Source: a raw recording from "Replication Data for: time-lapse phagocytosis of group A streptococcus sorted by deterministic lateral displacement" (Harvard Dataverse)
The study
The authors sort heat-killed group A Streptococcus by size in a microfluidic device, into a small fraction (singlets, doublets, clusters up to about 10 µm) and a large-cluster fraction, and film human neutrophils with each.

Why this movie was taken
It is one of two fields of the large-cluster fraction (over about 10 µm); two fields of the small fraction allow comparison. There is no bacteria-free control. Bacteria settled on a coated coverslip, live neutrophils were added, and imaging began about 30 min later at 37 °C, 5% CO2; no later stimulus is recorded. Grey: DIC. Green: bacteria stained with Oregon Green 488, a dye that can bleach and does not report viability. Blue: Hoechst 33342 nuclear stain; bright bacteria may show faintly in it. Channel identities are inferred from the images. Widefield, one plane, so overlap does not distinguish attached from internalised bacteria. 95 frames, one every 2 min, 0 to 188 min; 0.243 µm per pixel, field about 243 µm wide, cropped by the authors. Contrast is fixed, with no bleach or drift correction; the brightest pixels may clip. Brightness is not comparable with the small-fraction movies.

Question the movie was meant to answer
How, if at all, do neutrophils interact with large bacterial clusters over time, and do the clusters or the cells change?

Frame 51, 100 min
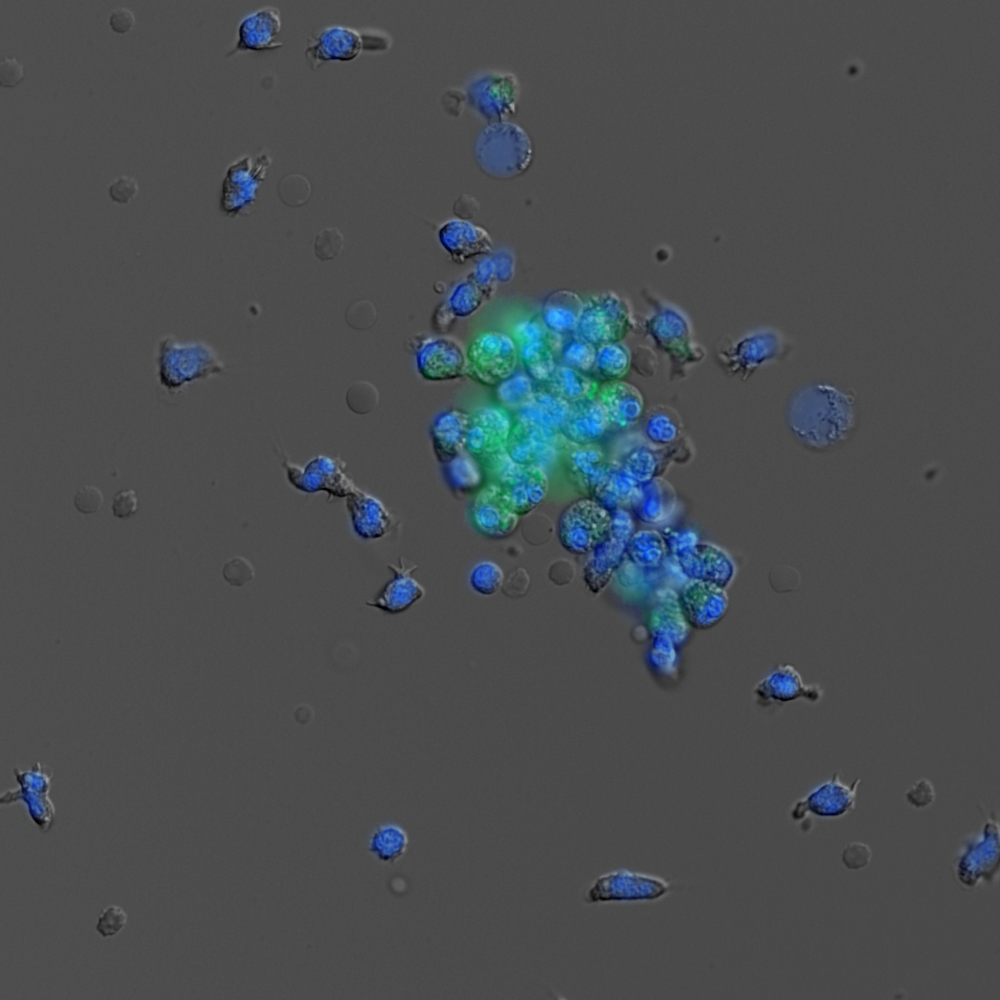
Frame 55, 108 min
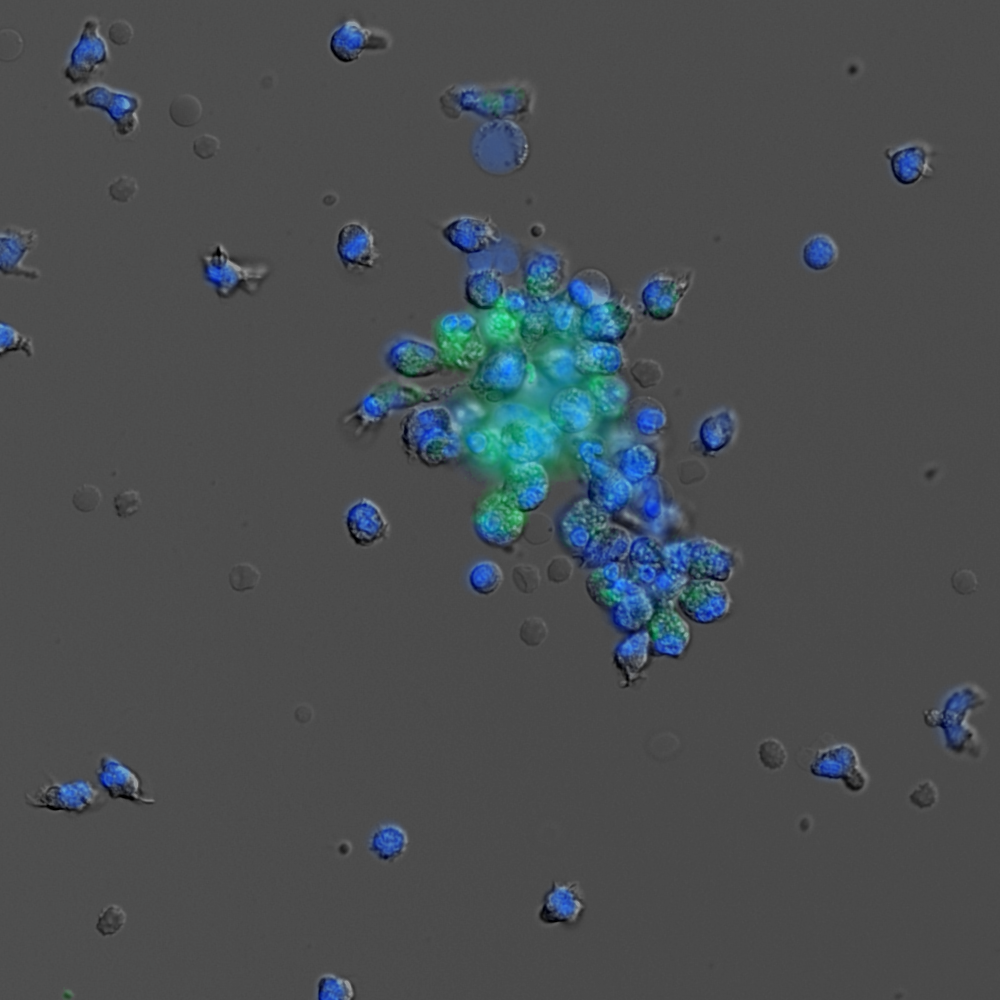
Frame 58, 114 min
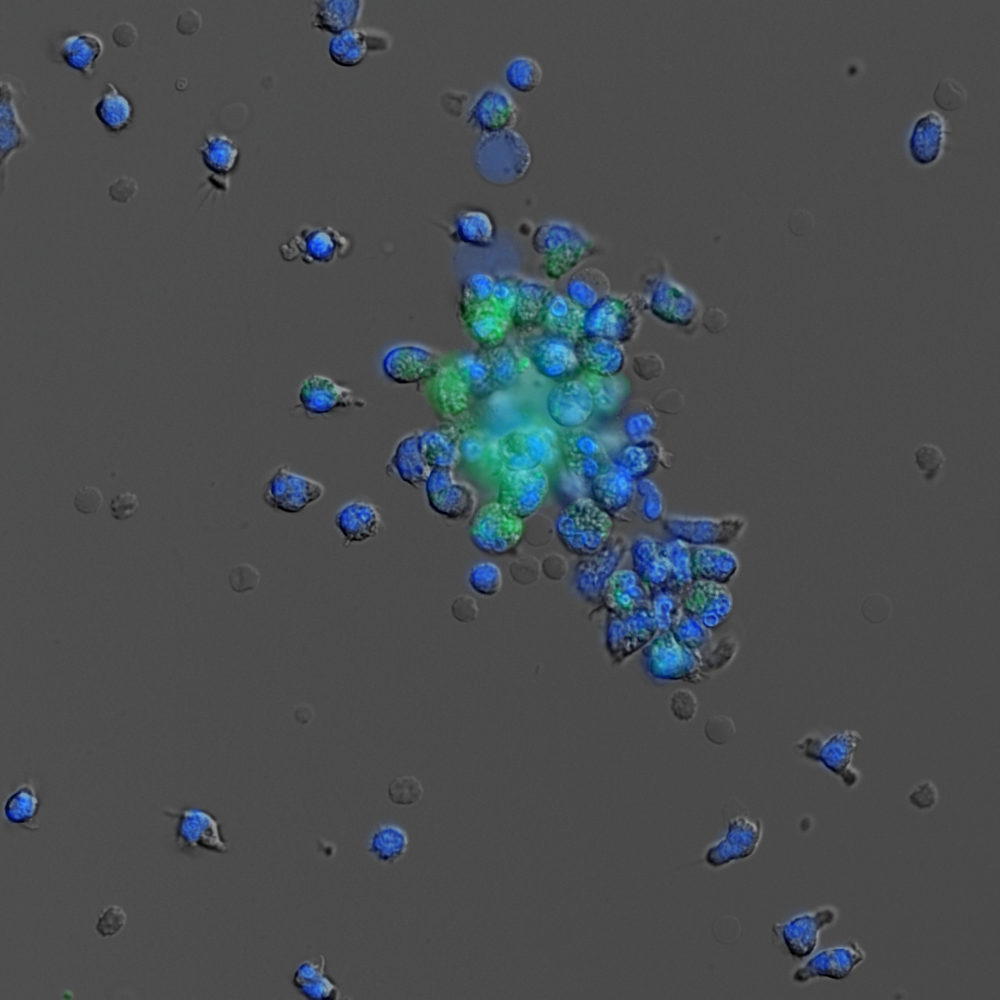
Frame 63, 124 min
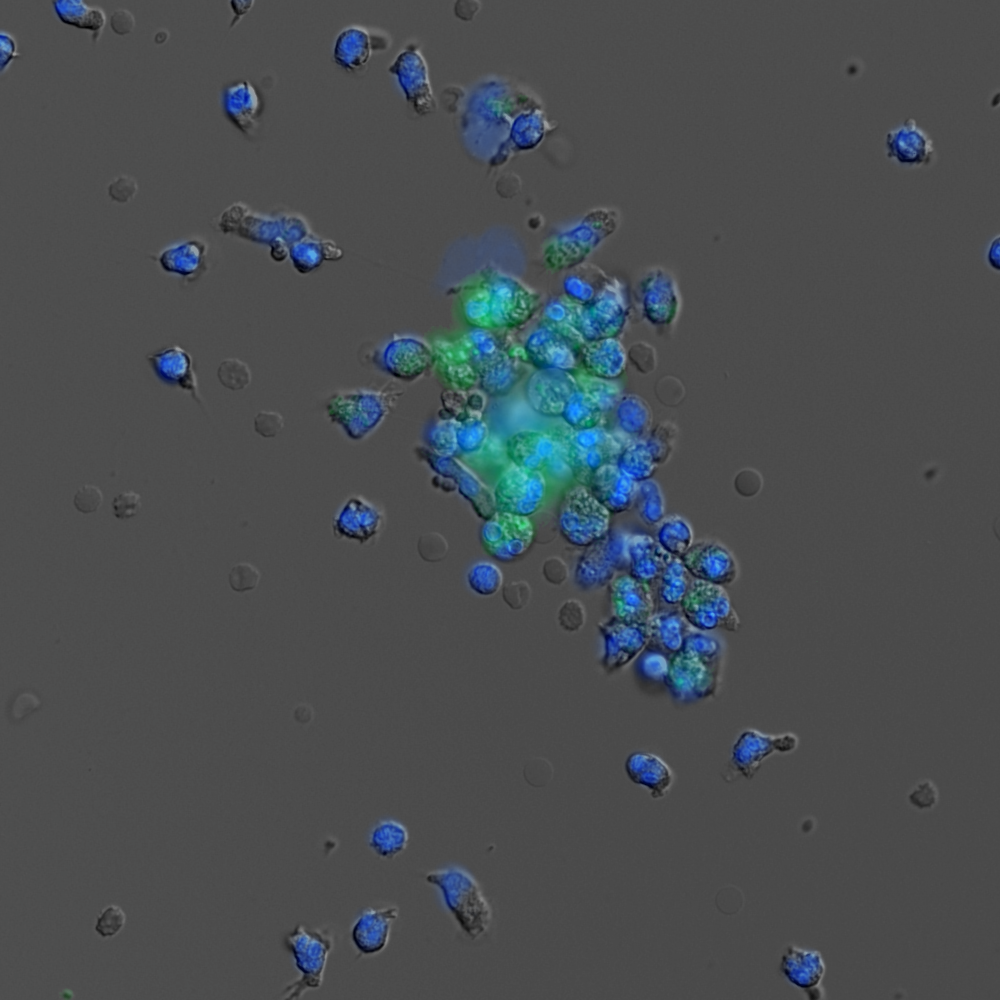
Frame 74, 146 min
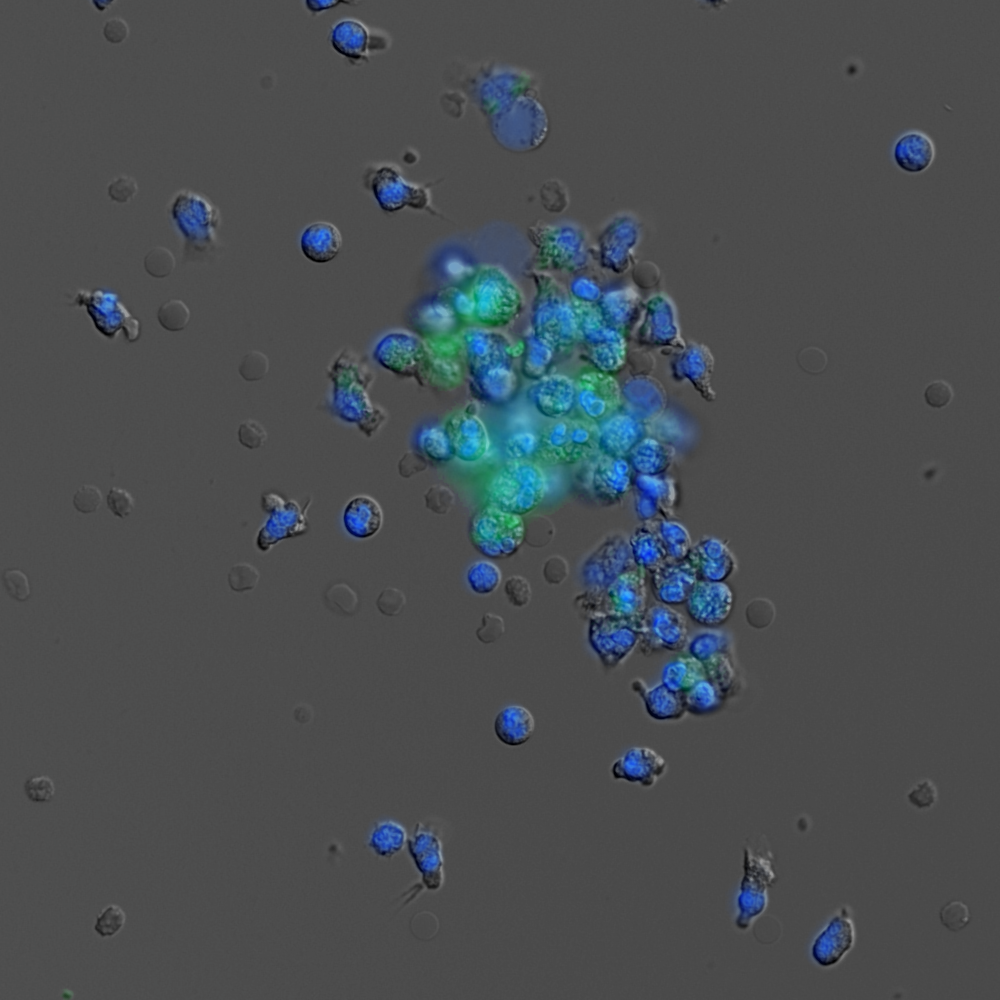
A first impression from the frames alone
A lobed nucleus expands abruptly into a cloud that stays anchored for about 80 min. Frames: a two-lobed, soft Hoechst body is evident by 96-100 min beside crawling neutrophils. It broadens at 106 min, becomes a wide dim cloud at 108-114 min while adjacent nuclei stay sharp, reaches about 22 µm and is still there at 188 min. I cannot find the body clearly at 90 min, so it may have arrived with a visiting neutrophil rather than belonging to a cluster-bound cell. Established knowledge: NET formation includes loss of nuclear lobes, chromatin swelling and release. Inference: NET-like release or lysis. The anchoring is unusual because flow carries other swollen bodies away, and neutrophils repeatedly visit without removing the cloud.

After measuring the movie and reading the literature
Bare two-lobed nucleus swells into a stuck cloud
In one event beside a clump of dead bacteria, a two-lobed white-cell nucleus with no visible cell body around it swelled to well over twice its area with little change in DNA stain, then spread into a faint cloud that stayed there for over an hour.

The event is real, but it is one event in one of four movies, and its mechanism cannot be tested here: there is no membrane-impermeant dye, NET marker or z-stack.

At the upper edge of the main cluster a smooth, two-lobed nucleus lies beside a crawling neutrophil from 92 min, slightly earlier than first reported. Its area rises from 64 to 107 um2 between 98 and 108 min, with a pause at 102-104 min, and reaches 146 at 112 min; a cloud about 20 um wide follows and persists to 188 min. Integrated Hoechst changes little to 112 min and is close to one isolated nucleus, so this looks like dilution of one nucleus's DNA. Later totals depend on threshold and are not relied on.

Focus change is a poor explanation. Blurring the early nucleus to the later area brings its lobes together to 2.3 um; the measured lobes instead move from 3.0 to 6.1 um apart. Edges do soften with time, so some blur may contribute, and rotation cannot be ruled out.

Recovered DIC shows no granular cytoplasm or ruffled outline around the lobes, unlike the neutrophil touching them. The cell may therefore have lost its contents before its nucleus swelled. In the nearest paper opened, chromatin swells inside a rounded cell and then bursts it. NET-like release and plain lysis both fit.

Backtracking leads to one encounter: at 88 min a neutrophil approaches a round cell, at 90 min they overlap, and at 92 min a normal neutrophil and the bare nucleus sit side by side. That the nucleus came from the round cell is a suggestion only.

The claim that anchoring is unusual fails. A rimmed, swollen sphere near the top of this field persists from 40 min, and one in the second large-cluster movie is fixed for about 100 min. Those are a different end form. The small-fraction movies show no pale swollen bodies, but they are shorter, with fewer cells.

Chromatin swelling and release at swarms are well known. Two studies report no NETosis with killed bacteria, so a case beside heat-killed streptococci is mildly notable, though light damage or spontaneous lysis could cause it. The record does not mention it, and the source paper could not be read. It is a measured single example of a known kind of neutrophil death.

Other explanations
1. Defocus of an intact nucleus (about 0.04): simulated blur reaches the 108-min area only with lobe separation falling to 2.3 um, against 6.1 measured. Partly against my reading: the 20-80% edge widens from 1.3-1.7 um at 98 min to 1.6-3.3 at 106-108 and 2.6-3.9 at 122, so some blur may contribute, and rotation of the body could also raise lobe separation.
2. Swollen ghost with an intact membrane (about 0.1): a nearby body from 40 min is a DIC-rimmed sphere with peripheral granules. The cloud shows no such rim and is irregular.
3. Programmed NETosis versus passive or mechanical lysis: undecided.
4. Phototoxic death as trigger (about 0.2): no unilluminated or bacteria-free control.
5. Display or bleaching (under 0.03): isolated nuclei brighten slightly, 168 to 204.
6. Green bleed-through (under 0.02): green/blue excess constant at 0.31-0.35.
7. Processing: single plane, no projection or time averaging is recorded; 1-px smoothing is far smaller than the change. Per-frame background subtraction and gamma affect the dim late cloud's measured area, not its existence.

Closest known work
Nearest, opened at passages: PMC6138659 (Neubert 2018). Human neutrophil chromatin expands within minutes, keeps its lobed shape while swelling, then ruptures the cell. Same: shape-preserving swelling, then spread. Left as new: one case in which the lobes swell with no visible cell body around them, beside heat-killed streptococci.
PMC8298094 (Isles 2021, opened at passages): chromatin release and balloon-like structures in zebrafish swarms; in vivo wounds, early swarm phase.
PMC7184738 (Hopke 2020, opened at passages): NETs in human swarms on live Candida, about 8 h.
PMC5423591 (opened at passages): heat- or UV-killed bacteria did not induce NETosis in 3-h imaging.
PMC10777075 (opened at passages): swarming on heat-killed bacterial particles, no NETosis observed.
PMC10980821 (search abstract only): NETosis rises with neutrophil density.
PMC13105093 and PMC13419584 (search abstracts only): anuclear neutrophil cytoplasts.

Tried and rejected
'Anchoring is unusual': rejected. In Large_cluster_2 a 14-um pale sphere arrives by 70 min and stays within about 2 px from 90 to 188 min; a second sphere in this movie persists from 40 to 188 min, moving about 17 um.
'Abrupt' expansion: narrowed to growth over about 10 min. My own earlier wording that area rises in every step was wrong: it is flat from 102 to 104 min.
Signal conservation through 138 min: narrowed to 112 min after a check.
Repeated neutrophil visits: seen; any attempt at removal is untestable.
Lobe valley/peak ratio was uninformative (0.95, 0.92, 0.89, 0.82, 0.79, 0.92). The DIC SD windows at 96 min and the background windows at 106 and 122 min were contaminated, and one edge ray failed. A check's tracker of the second sphere jumped between objects and is not used. The first pale-body search gave no output and was replaced by a check.

